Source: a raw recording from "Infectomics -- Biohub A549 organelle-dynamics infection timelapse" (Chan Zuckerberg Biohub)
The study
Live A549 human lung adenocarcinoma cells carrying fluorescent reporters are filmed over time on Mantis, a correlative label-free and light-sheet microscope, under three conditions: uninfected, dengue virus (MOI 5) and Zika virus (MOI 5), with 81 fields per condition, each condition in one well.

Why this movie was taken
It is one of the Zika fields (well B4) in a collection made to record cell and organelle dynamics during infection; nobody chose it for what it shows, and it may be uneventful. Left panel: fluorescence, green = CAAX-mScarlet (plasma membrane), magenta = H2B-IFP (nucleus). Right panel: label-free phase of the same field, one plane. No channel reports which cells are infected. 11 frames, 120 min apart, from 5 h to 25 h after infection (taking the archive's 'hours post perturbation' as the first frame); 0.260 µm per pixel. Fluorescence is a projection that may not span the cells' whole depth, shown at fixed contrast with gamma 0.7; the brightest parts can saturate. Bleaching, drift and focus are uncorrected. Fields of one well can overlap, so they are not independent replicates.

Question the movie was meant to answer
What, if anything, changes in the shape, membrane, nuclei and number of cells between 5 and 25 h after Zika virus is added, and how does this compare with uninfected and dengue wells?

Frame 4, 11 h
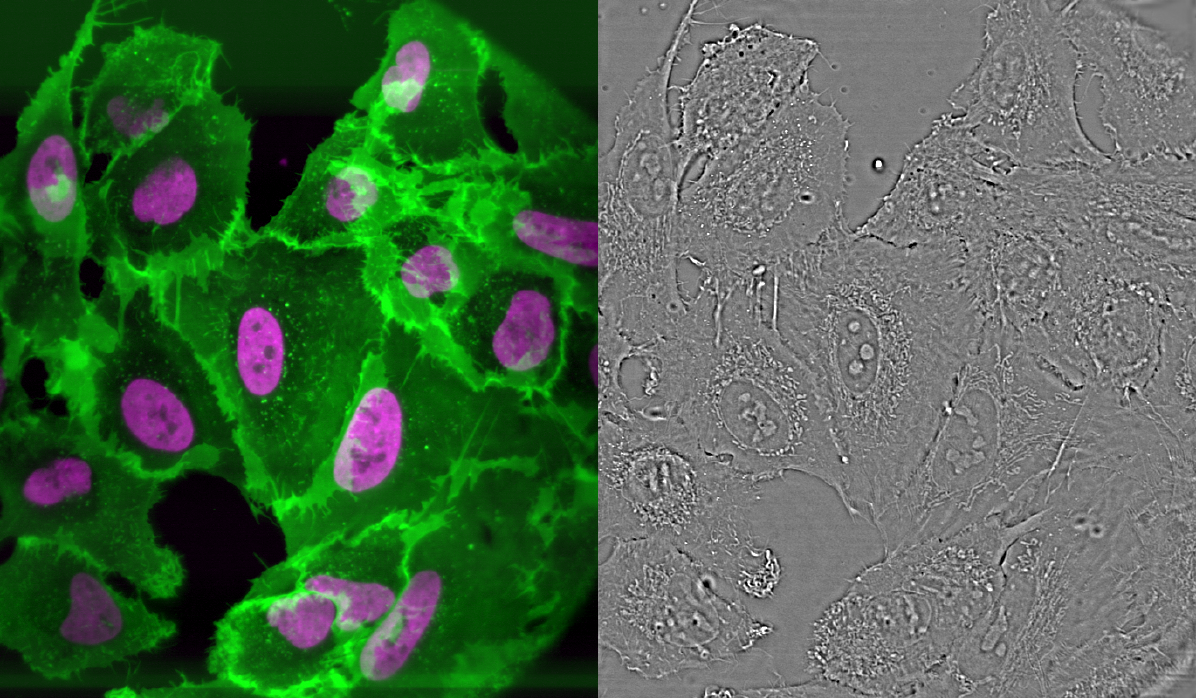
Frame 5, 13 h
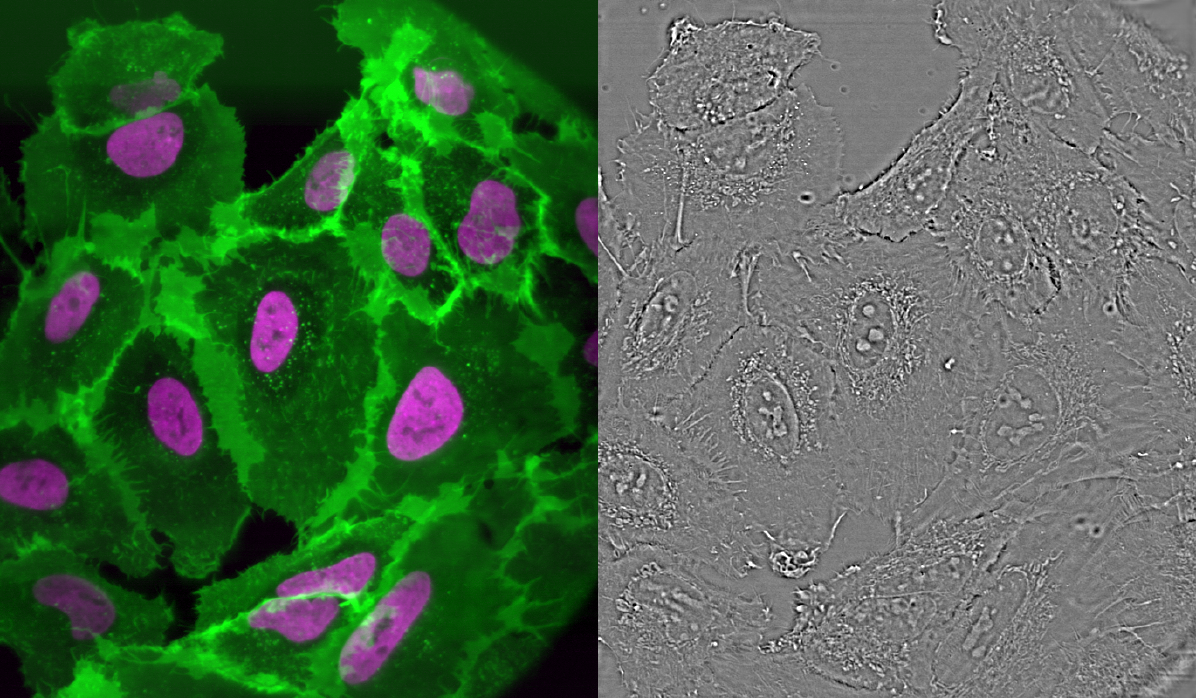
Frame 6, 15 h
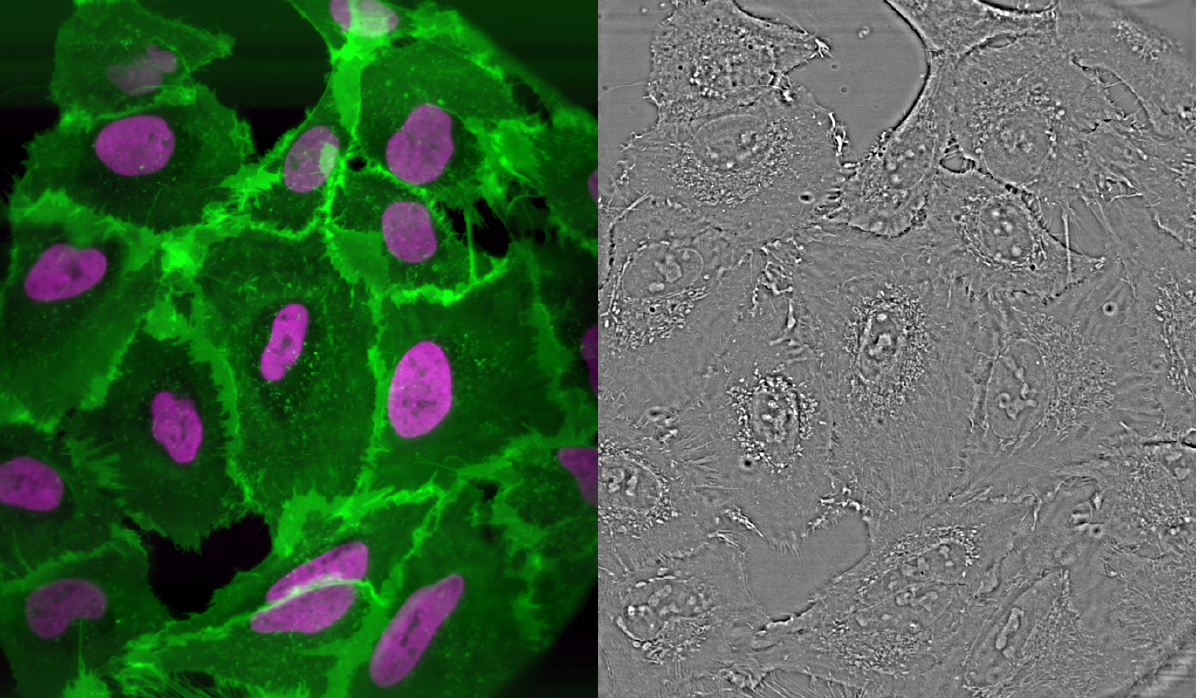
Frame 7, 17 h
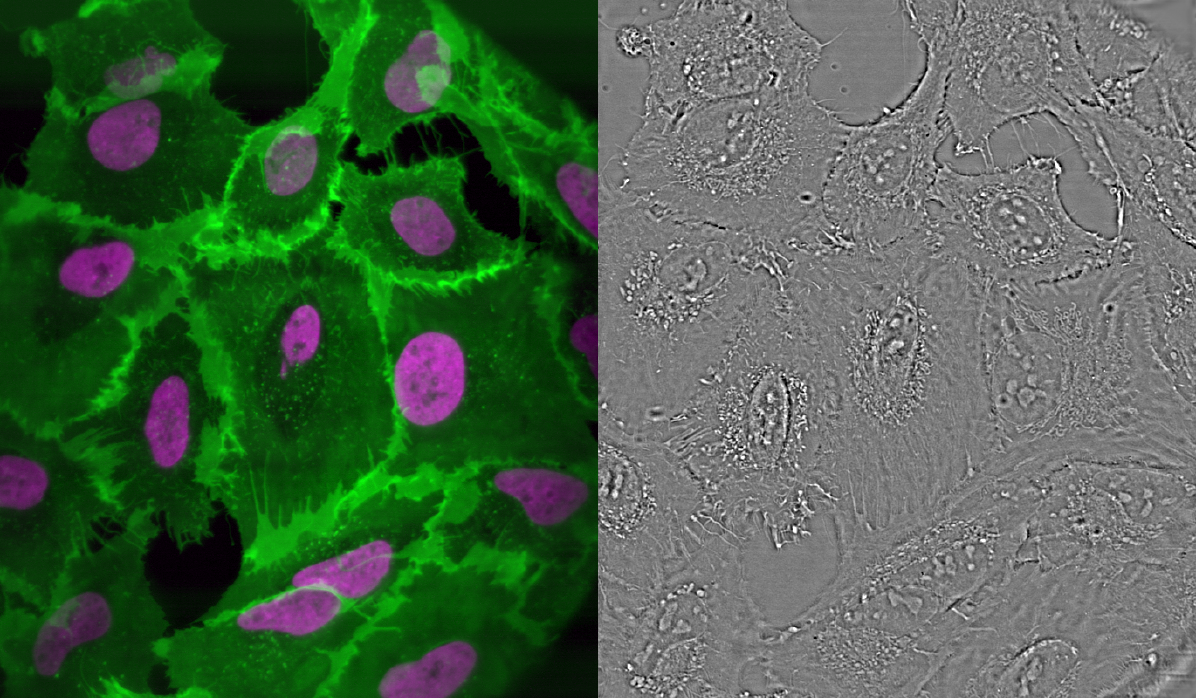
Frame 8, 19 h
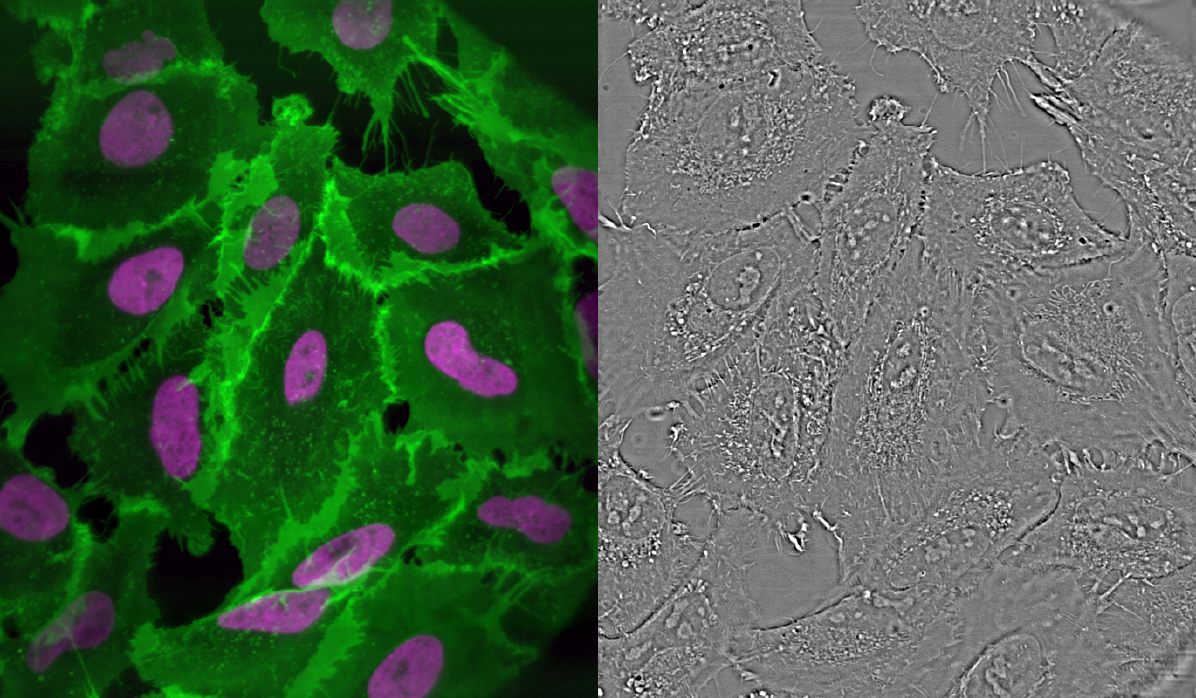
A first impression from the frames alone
A spread cell's nucleus loses about 40% of its projected area, extrudes a chromatin tail, then recovers. The nucleus narrows from about 250 µm² at 11 h, becomes waisted at 15 h and reaches about 145 µm² at 17 h with a thin H2B-positive tail. It is a smooth oval again at 19 h and about 235 µm² by 21 h. The cell stays attached and broadly spread at 17 h, and no neighbour's edge is seen pressing on the nucleus, so ordinary squeezing or rounding explains it poorly. At the smallest size, CAAX puncta and phase granules ring a CAAX-poor zone beside the tail. A temporary cytoskeletal cage, an organelle mass or a nuclear volume change could do this, and so could a nucleus that became taller without losing volume. Recovery would mean that severe nuclear distortion does not commit the cell to death.

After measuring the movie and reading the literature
A nucleus looks smaller for hours, then recovers
In one flat, attached cell in a Zika-treated well, the nucleus looked about half its earlier size at one time point, with one blurred end and a thin tail, and was a full smooth oval again four hours later; whether it tilted, was pushed or truly shrank cannot be settled from these flattened images, and a milder similar episode occurs in an uninfected well.

The test that would settle this, nuclear height and volume in the original stacks, cannot be run here. What is seen is one nucleus in one cell. With a threshold that follows bleaching, its projected area falls from 227 µm² at 11 h to 120 µm² at 17 h and returns to 213 µm² by 21 h and 264 µm² by 23 h. The cell stays spread throughout.

The episode has two parts. From 11 to 15 h the nucleus narrows from 12.4 to 9.3 µm at nearly constant length, and phase agrees: a real change of shape in the plane. At 17 h the lower end vanishes from the H2B projection, leaving a tail in that one frame. The lower edge is about twice as soft at 15-19 h (1.1-1.3 µm against about 0.6), while the top stays sharp. The remaining chromatin is dimmer than at 13 and 21 h (0.78, lowest of 8 nuclei; others 0.93-1.08). Compaction should brighten it. I therefore favour an end tilted or shifted relative to a projection that may not cover the cell's depth, at about even odds. Projection could thus have produced the 17 h shortening and the apparent tail; it is unlikely to have produced the earlier narrowing with sharp sides.

Several measurements do not help this reading. Summed H2B halves, but overlapping nuclei do not look additive, suggesting a maximum projection in which the sum simply follows area. CAAX intensity shows no thickening at 17 h. A neighbour loses area at 15 h without dimming (0.68 and 1.00), and its nucleoli carry normal H2B. A real push by the granules and CAAX puncta that fill the site at 17-19 h remains a serious rival, though no organelle is labelled and the granules are still there when the nucleus is smooth.

A viral cause is unsupported. A milder similar episode, 235 to 171 to 246 µm² with one frayed end, occurs in 1 of 3 uninfected movies (1 of 54 tracks), against 2 of 17 tracks here, 0 of 14 in another Zika field and 0 of 12 in dengue. These numbers cannot give rates. Zika's replication compartment is known to dent nuclei (PMC8699624), and shape change at constant volume is established (PMC8730821); only the recovery within four hours in one cell is left as new. This cell was alive 8 h after its smallest frame, which says little about severe distortion in general.

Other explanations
(1) An organelle or centrosomal mass really indents and pushes the lower end: about 33%. For: phase granules and CAAX puncta occupy the site at 17-19 h; Zika viroplasms are published to dent nuclei. Against: the nucleus is smooth at 21 h while granules remain beside it; a similar episode occurs without virus. No organelle marker; untested. It can coexist with the leading reading.
(2) True volume loss and recovery: about 8%. Against: H2B dims rather than brightens. Untestable without stacks.
(3) Chromatin herniation or rupture with a tail later retracted: about 6%. For: H2B-positive tail at 17 h. Against: one frame, continuous with the soft edge, no leftover fragment. No envelope marker.
(4) Pure processing artefact (global defocus, bleaching, segmentation, cell swap): about 3%. Top edge sharp; seven other nuclei do not dim together; nuclear texture and position followed by eye.
Zika as the cause is unsupported: infection of this cell is unknown and a milder similar dip occurs without virus.

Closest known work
Nearest: PMC8699624 (opened in passages): Zika viroplasm beside the nucleus in 23% of cells at 12 h and 79% at 24 h, the nucleus typically distorted to a bean shape. Same: one-sided mass and distorted nucleus, similar hours. Differs: SNB19 cells with viral stains in the passages read; no shrink-and-recover. Left as new: only the return to a smooth oval within 4 h in one live cell of unknown infection state.
PMC13288479 (opened in passages): Zika and West Nile replication vesicles cluster on one side of the nucleus in A549, about 80% of Zika-infected cells at 24 h. Same cell line; fixed; no nuclear area in the passages read.
PMC8730821 (opened in passages): nuclei change between many shapes at constant volume because the lamina has excess area. Allows a reversible projected-area change without volume change; not about infection.
PMC10308086, PMC12910434 (openings only): same principle. PMC10766649 (opening only): SUN2 links nucleus and cytoskeleton in flavivirus replication; no reversible deformation in the text seen.

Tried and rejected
Bleaching-driven area loss: rejected by per-frame thresholds. Saturation: none from 11 h. Global defocus: top edge sharp. CAAX ring as a thickness test: uninformative. My earlier suggestion that a neighbour's nucleolus lay outside its H2B outline: withdrawn after measurement. Summed H2B as proof of chromatin leaving the slab: withdrawn, since it follows area under a maximum projection. Within-track slope of brightness on area: target 0.23, other main tracks -0.30 to 0.44, so over the whole track the target is not unusual; only the 17 h dip stands out. Soft-edge census: 14/68 nucleus-frames in the main movie, 4/48 other Zika, 25/275 uninfected, 6/36 dengue; detects this event at 17 and 19 h but misses the visible uninfected match and picks up faint or overlapped nuclei; shows only that soft edges occur without virus. Most other automatic dips were mitosis, lobed nuclei or split masks, discarded by eye.

